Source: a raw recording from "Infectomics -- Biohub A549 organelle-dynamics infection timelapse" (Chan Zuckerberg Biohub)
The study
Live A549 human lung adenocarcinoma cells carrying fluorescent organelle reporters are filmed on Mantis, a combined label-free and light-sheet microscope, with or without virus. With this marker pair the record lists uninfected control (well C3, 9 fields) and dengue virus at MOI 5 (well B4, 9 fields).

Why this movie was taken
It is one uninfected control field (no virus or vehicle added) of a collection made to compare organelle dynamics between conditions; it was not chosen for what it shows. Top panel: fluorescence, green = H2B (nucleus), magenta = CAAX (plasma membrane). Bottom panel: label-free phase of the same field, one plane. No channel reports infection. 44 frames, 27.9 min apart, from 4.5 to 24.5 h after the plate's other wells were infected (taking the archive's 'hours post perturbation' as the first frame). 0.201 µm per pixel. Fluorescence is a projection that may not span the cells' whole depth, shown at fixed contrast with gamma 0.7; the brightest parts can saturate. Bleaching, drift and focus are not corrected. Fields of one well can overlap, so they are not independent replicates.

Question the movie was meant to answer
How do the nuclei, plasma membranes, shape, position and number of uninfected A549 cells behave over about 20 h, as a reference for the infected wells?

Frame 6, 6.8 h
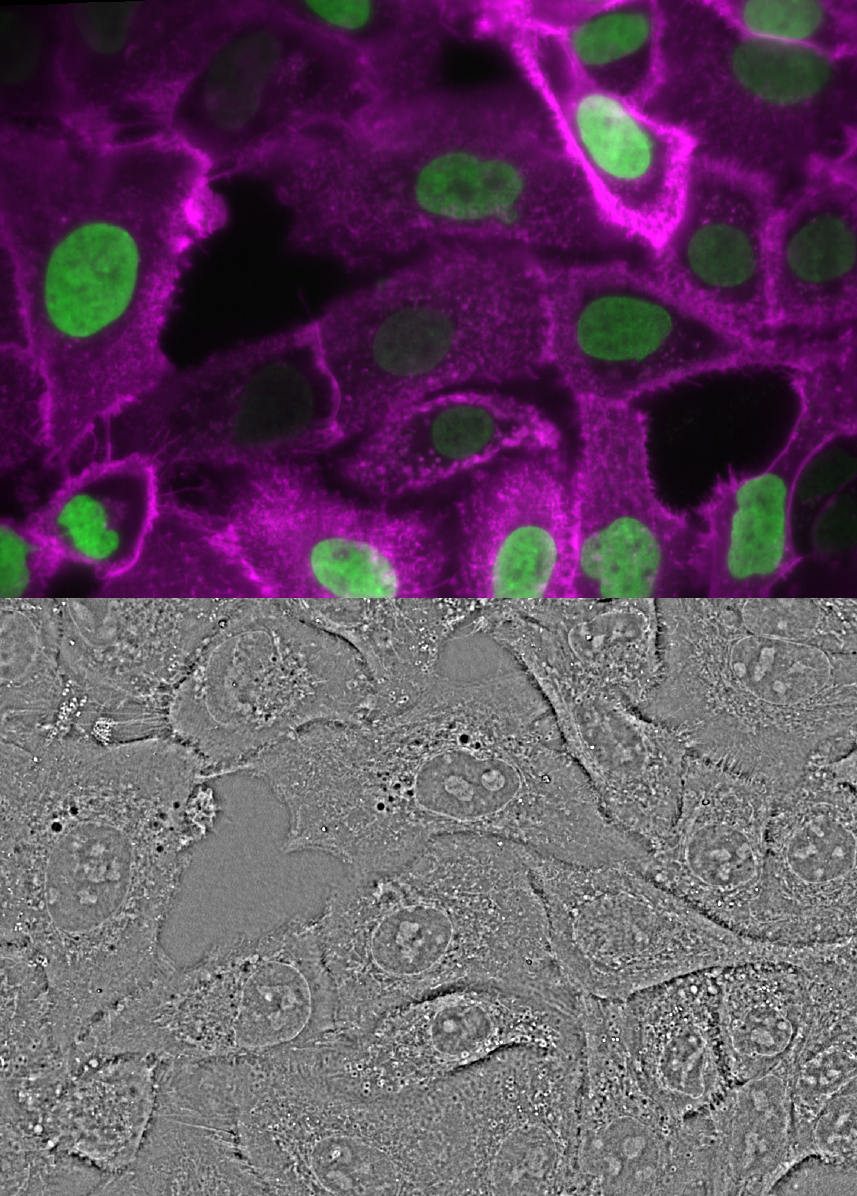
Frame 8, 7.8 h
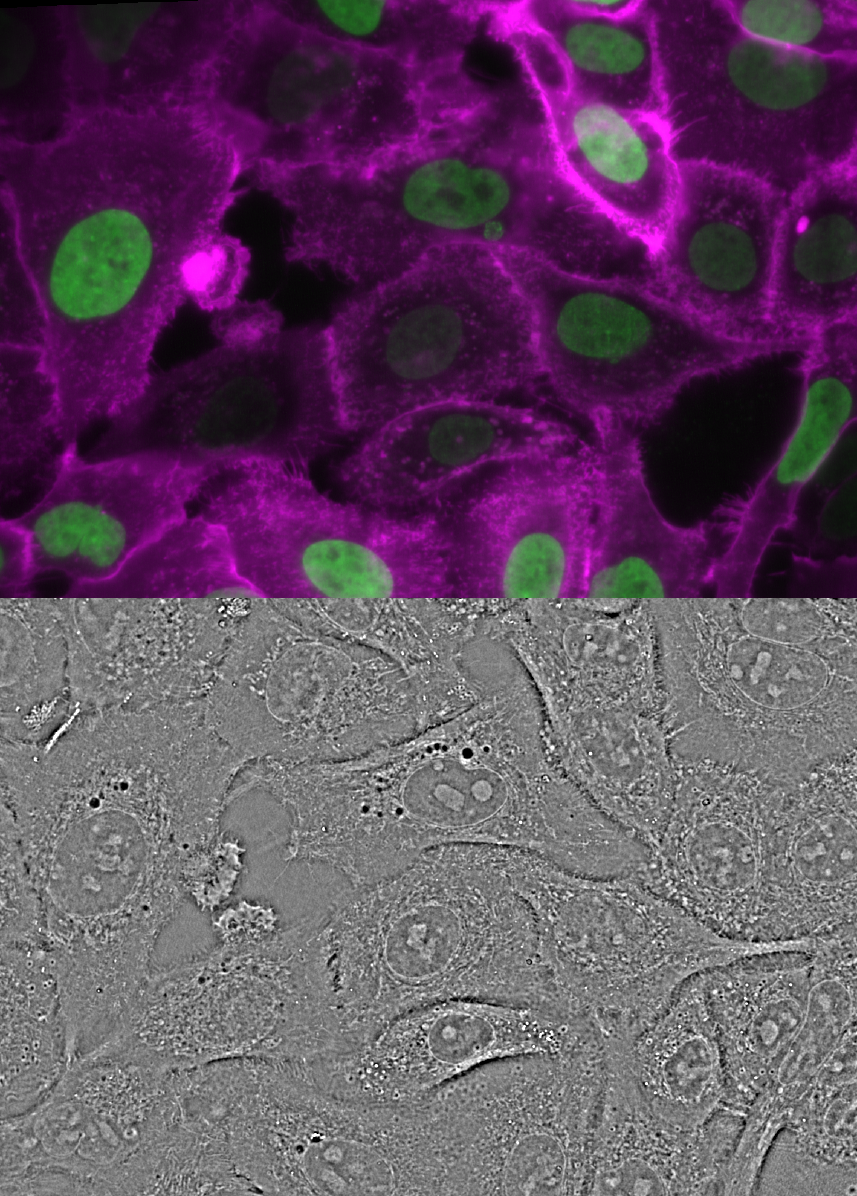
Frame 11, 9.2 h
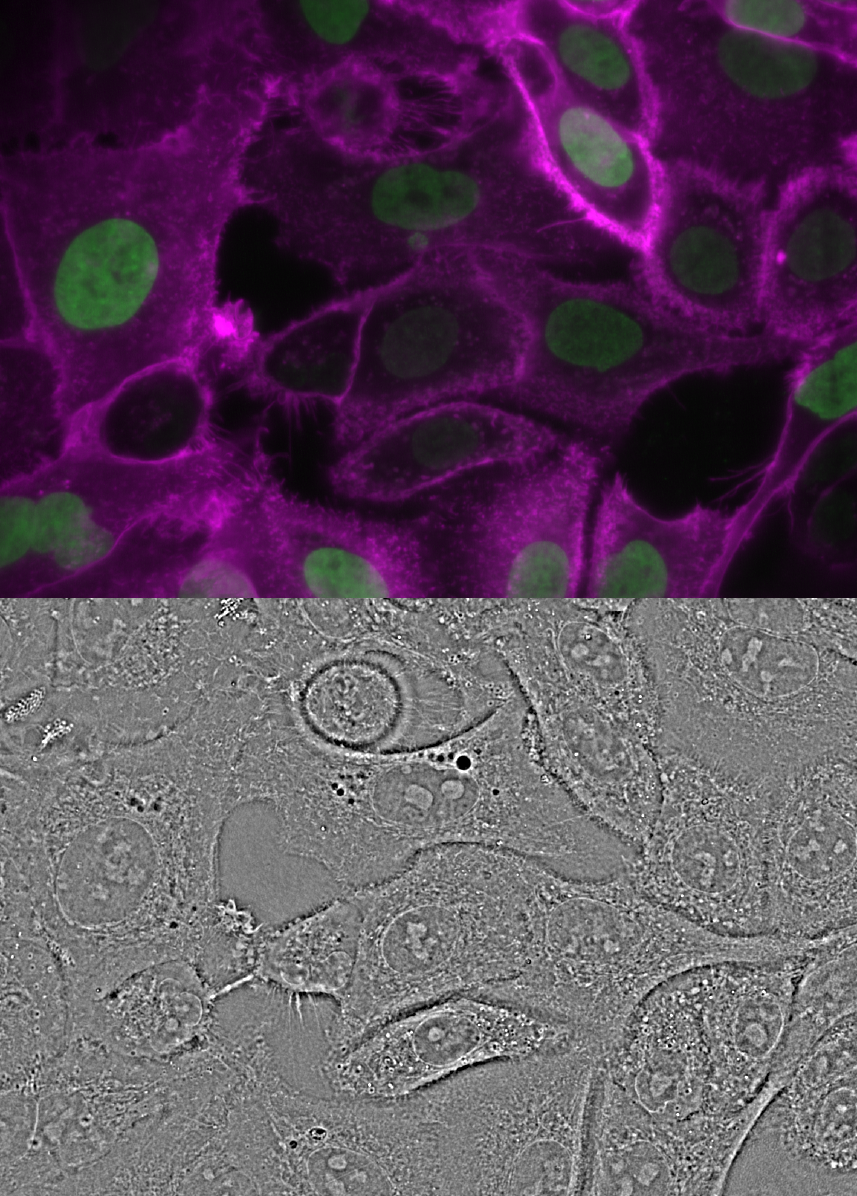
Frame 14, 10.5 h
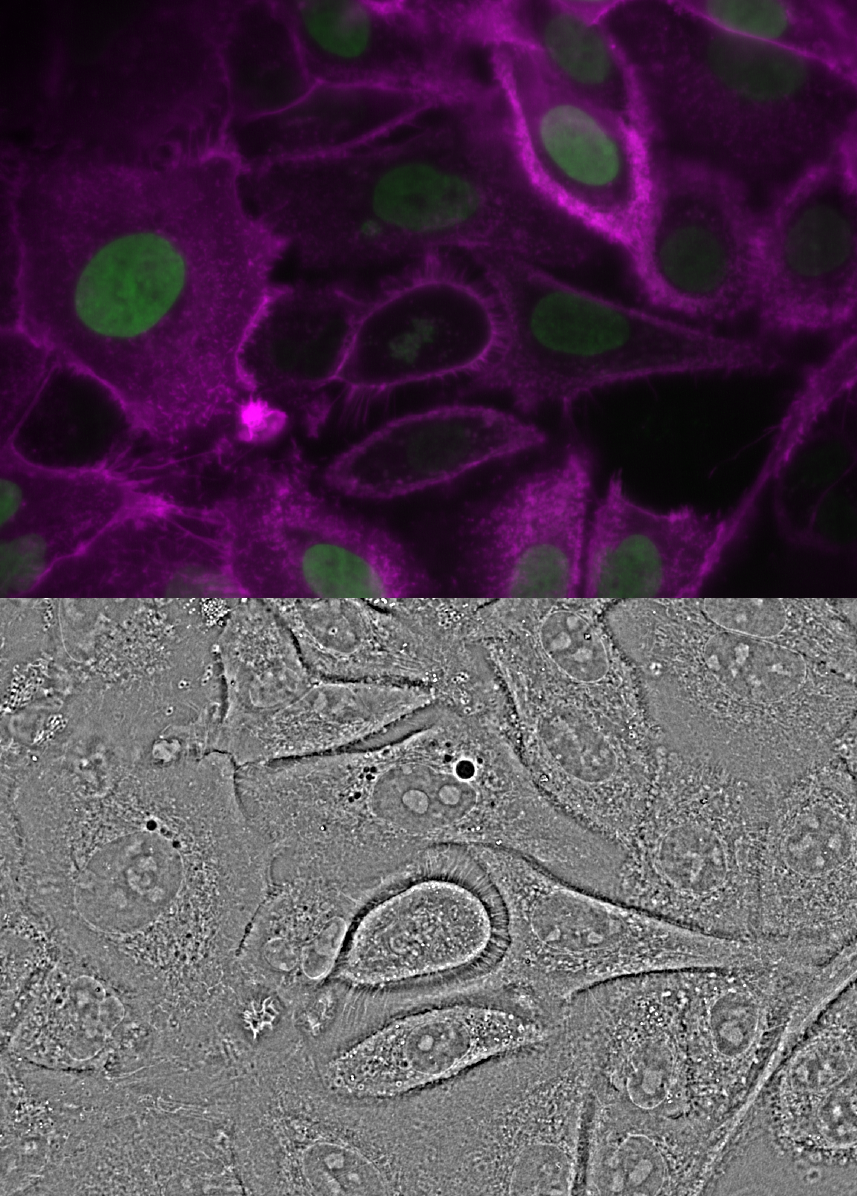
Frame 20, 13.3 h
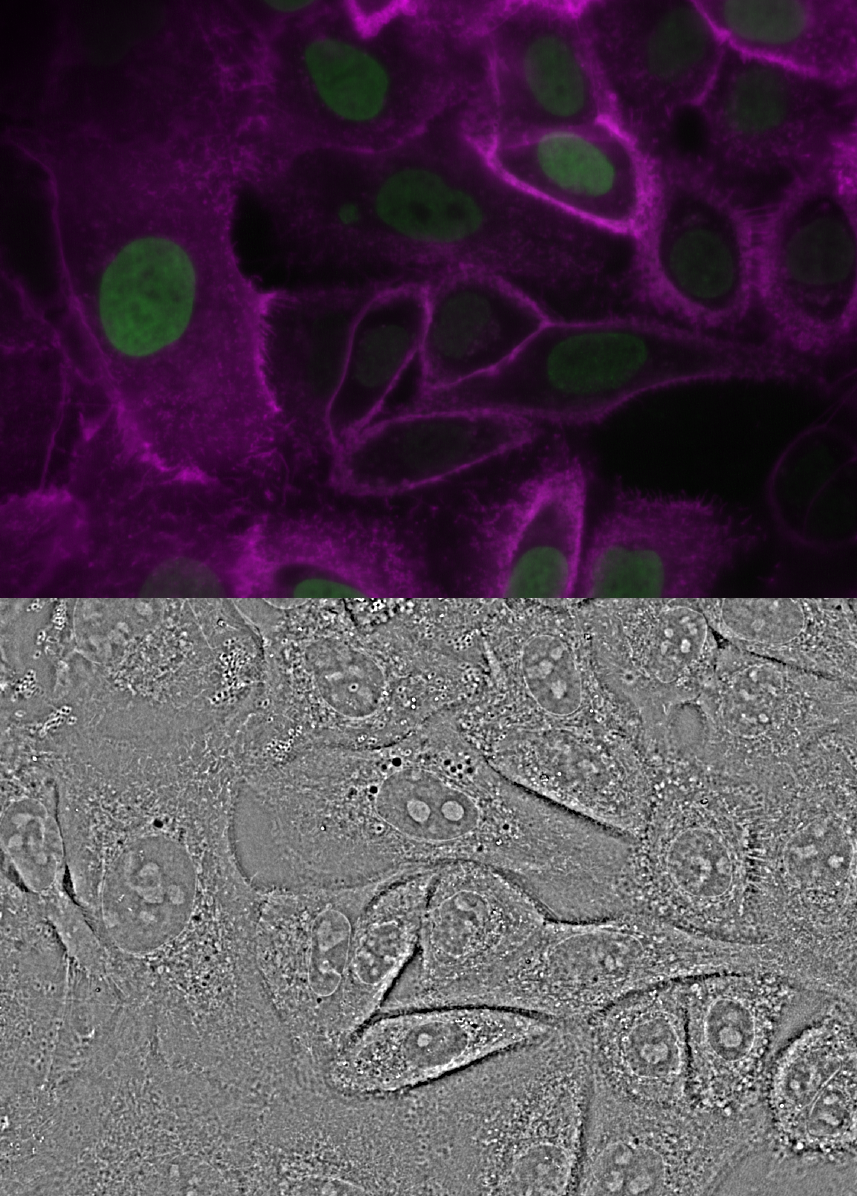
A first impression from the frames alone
Divisions fall mostly in cells with faint H2B, while several of the brightest nuclei never divide. The cells rounding at 8.2, 9.2, 10.5 and 18.5 h all have faint H2B beforehand. The large left-hand, membrane-bright, bilobed and spindle cells start among the brighter nuclei and stay in interphase for 20 h in view. The lower-left cell at 6.4 h is a brighter exception. Inference: high reporter load or light dose may slow the cycle, cycling cells may dilute or silence the reporter, or large bright nuclei may be polyploid or senescent-like. The number is small, but the bias would matter for any division count that segments nuclei by H2B: it would miss the most proliferative cells.

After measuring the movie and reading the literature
Brightly labelled lung cancer cells divide less often
In one well of uninfected A549 cells, 1 of the 17 most brightly labelled nuclei divided over 20 hours against 23 of 58 dimmer cells, but the membrane label predicts this equally well and the cause is untested.

The cause is not established: no control here separates reporter load from label retention or cell shape, and the membrane label predicts division as well as H2B does (AUC 0.78 and 0.79, rho 0.82, n=70). What is seen is a bias. In five control fields of one well, 24 of 75 cells divided within 20 h, but only 1 of the 17 brightest nuclei against 23 of 58 dimmer ones.

In the main movie I followed 21 cells on phase and measured H2B at 5.4 h, before most bleaching and after most saturation. Six divided, four from the dimmest third and none from the brightest; alone this is p=0.08. Two divisions, at 12.4 and 17.1-17.5 h, were not in the reader's list. The reader's bilobed and spindle examples are middling, and the 18.5 h cell has no traceable starting nucleus.

The four other fields, not used to form the idea, gave 10, 5 and 3 divisions from dim, middle and bright thirds of 18 (p=0.010; within-field permutation p=0.024). Dropping doubtful cells weakens this to p=0.053-0.057. One field, with no bright nuclei, runs the other way. Pooled, the result survives dropping any field (p at most 0.021), but 10% random mislabelling lifts p above 0.04 in a quarter of trials. Scoring was by one non-blind observer.

The relation is not simply "fainter divides more". Among three H2B-null cells one divided, and below 0.6 the trend is weak (p=0.06). Bright cells can divide.

Nuclear area does not differ, and two of the largest nuclei divided, so large, polyploid nuclei are not a general answer. Light damage is not favoured, as divisions continue throughout and some bright cells divide late, but there is no unlit field. Because H2B and CAAX rise together, brightness may stand for total reporter level, for cell thickness seen through a partial projection, or for channel bleed. Bleaching cannot create the ranking, which was made at one early frame.

The claimed practical risk is overstated for early frames: very dim nuclei were still segmented, and only H2B-null cells would be missed. Severe bleaching is the larger hazard later.

The nearest paper opened (PMC10620154) shows light prolonging mitosis in H2B cells sorted for low expression; label retention by rarely dividing cells is known (abstract). What is left as new is this count in this line: a control warning, with the cause open.

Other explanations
1. Sampling or scoring bias (about 20%): 24 divisions, one well, non-blind, some uncertain identities (C_3_001000 labels 3, 5, 20; a prolonged rounding in C_3_001001). For: without ambiguous cells the other four fields give p=0.053-0.057; 10% random mislabelling takes p above 0.04 in a quarter of trials. Against: within-field permutation p=0.004, leave-one-field-out p at most 0.021, adverse recoding p=0.009.
2. Cell shape, thickness or subpopulation, with brightness only a marker (about 20%). For: CAAX predicts as well as H2B; in a joint model neither is separable (coefficients -0.75, 95% interval -2.14 to 0.26, and -0.44, -2.14 to 0.90). Channel bleed over the nucleus could also make them agree.
3. Light dose acting through the reporter (about 10%). Against: divisions spread evenly (about 8, 9, 7 in frames 1-15, 16-30, 31-44, my tally), and two bright cells divided late (frames 29-32). No unlit field, so untested.
4. Polyploid or senescent large nuclei: not supported as the general cause; area does not differ and two of the largest nuclei (285, 288 µm2) divided. Possible for single lobed bright nuclei. No ploidy or senescence marker.
5. Bleaching, saturation or projection: brightness was ranked at one early frame, so bleaching over time cannot create the order. Saturation only compresses the top. A projection not spanning the cell could dim or brighten nuclei by height; not excluded, and part of rival 2.

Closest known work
Nearest opened: PMC10620154 (passages). RPE1 and BJ-5ta with H2B-mNeonGreen; high blue light prolongs mitosis, and Methods sort stable cells with LOW expression. Same: H2B reporter, light load. Differs: duration of mitosis, not whether cells divide, and not by reporter level in the passages read.
PMC2408727 (passages opened): H2B-GFP mice; leaky, uneven expression confounds label retention, and the authors discuss possible effects on chromatin. Same caution that brightness need not record division history. Differs: mouse blood stem cells, no time-lapse division score.
PMC3404087 (abstract only): inducible H2B-GFP pulse-chase; dividing cells lose label, rarely dividing cells retain it. Same direction. Differs: pulse-chase in tissue; the promoter here is unknown.
PMC12738901, PMC8718804 (abstracts only): light dose and mitotic timing or motility, not reporter level.
Left as new: only the count itself, starting reporter level against division within 20 h in this A549 line. No paper with that test was found in checks, which match titles and abstracts only.

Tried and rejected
Ranking by frame 1: bright nuclei saturate. Overlap by phase correlation: zero-shift fixed pattern, inconclusive for small overlaps. Picture checks of ambiguous events gave no images; nucleus tracks used for a few. The C_3_001000 lower-left rounding at frames 26-28 has an uncertain mother; left out, then added as adverse. The first CAAX model failed on a syntax error and was rerun; it did not separate the reporters. Nominal starting values: two mothers mitotic at or before frame 3 (0.80 and 0.25, from frames 1-2), three H2B-null cells (0.004); these five are absent from the n=70 CAAX test.

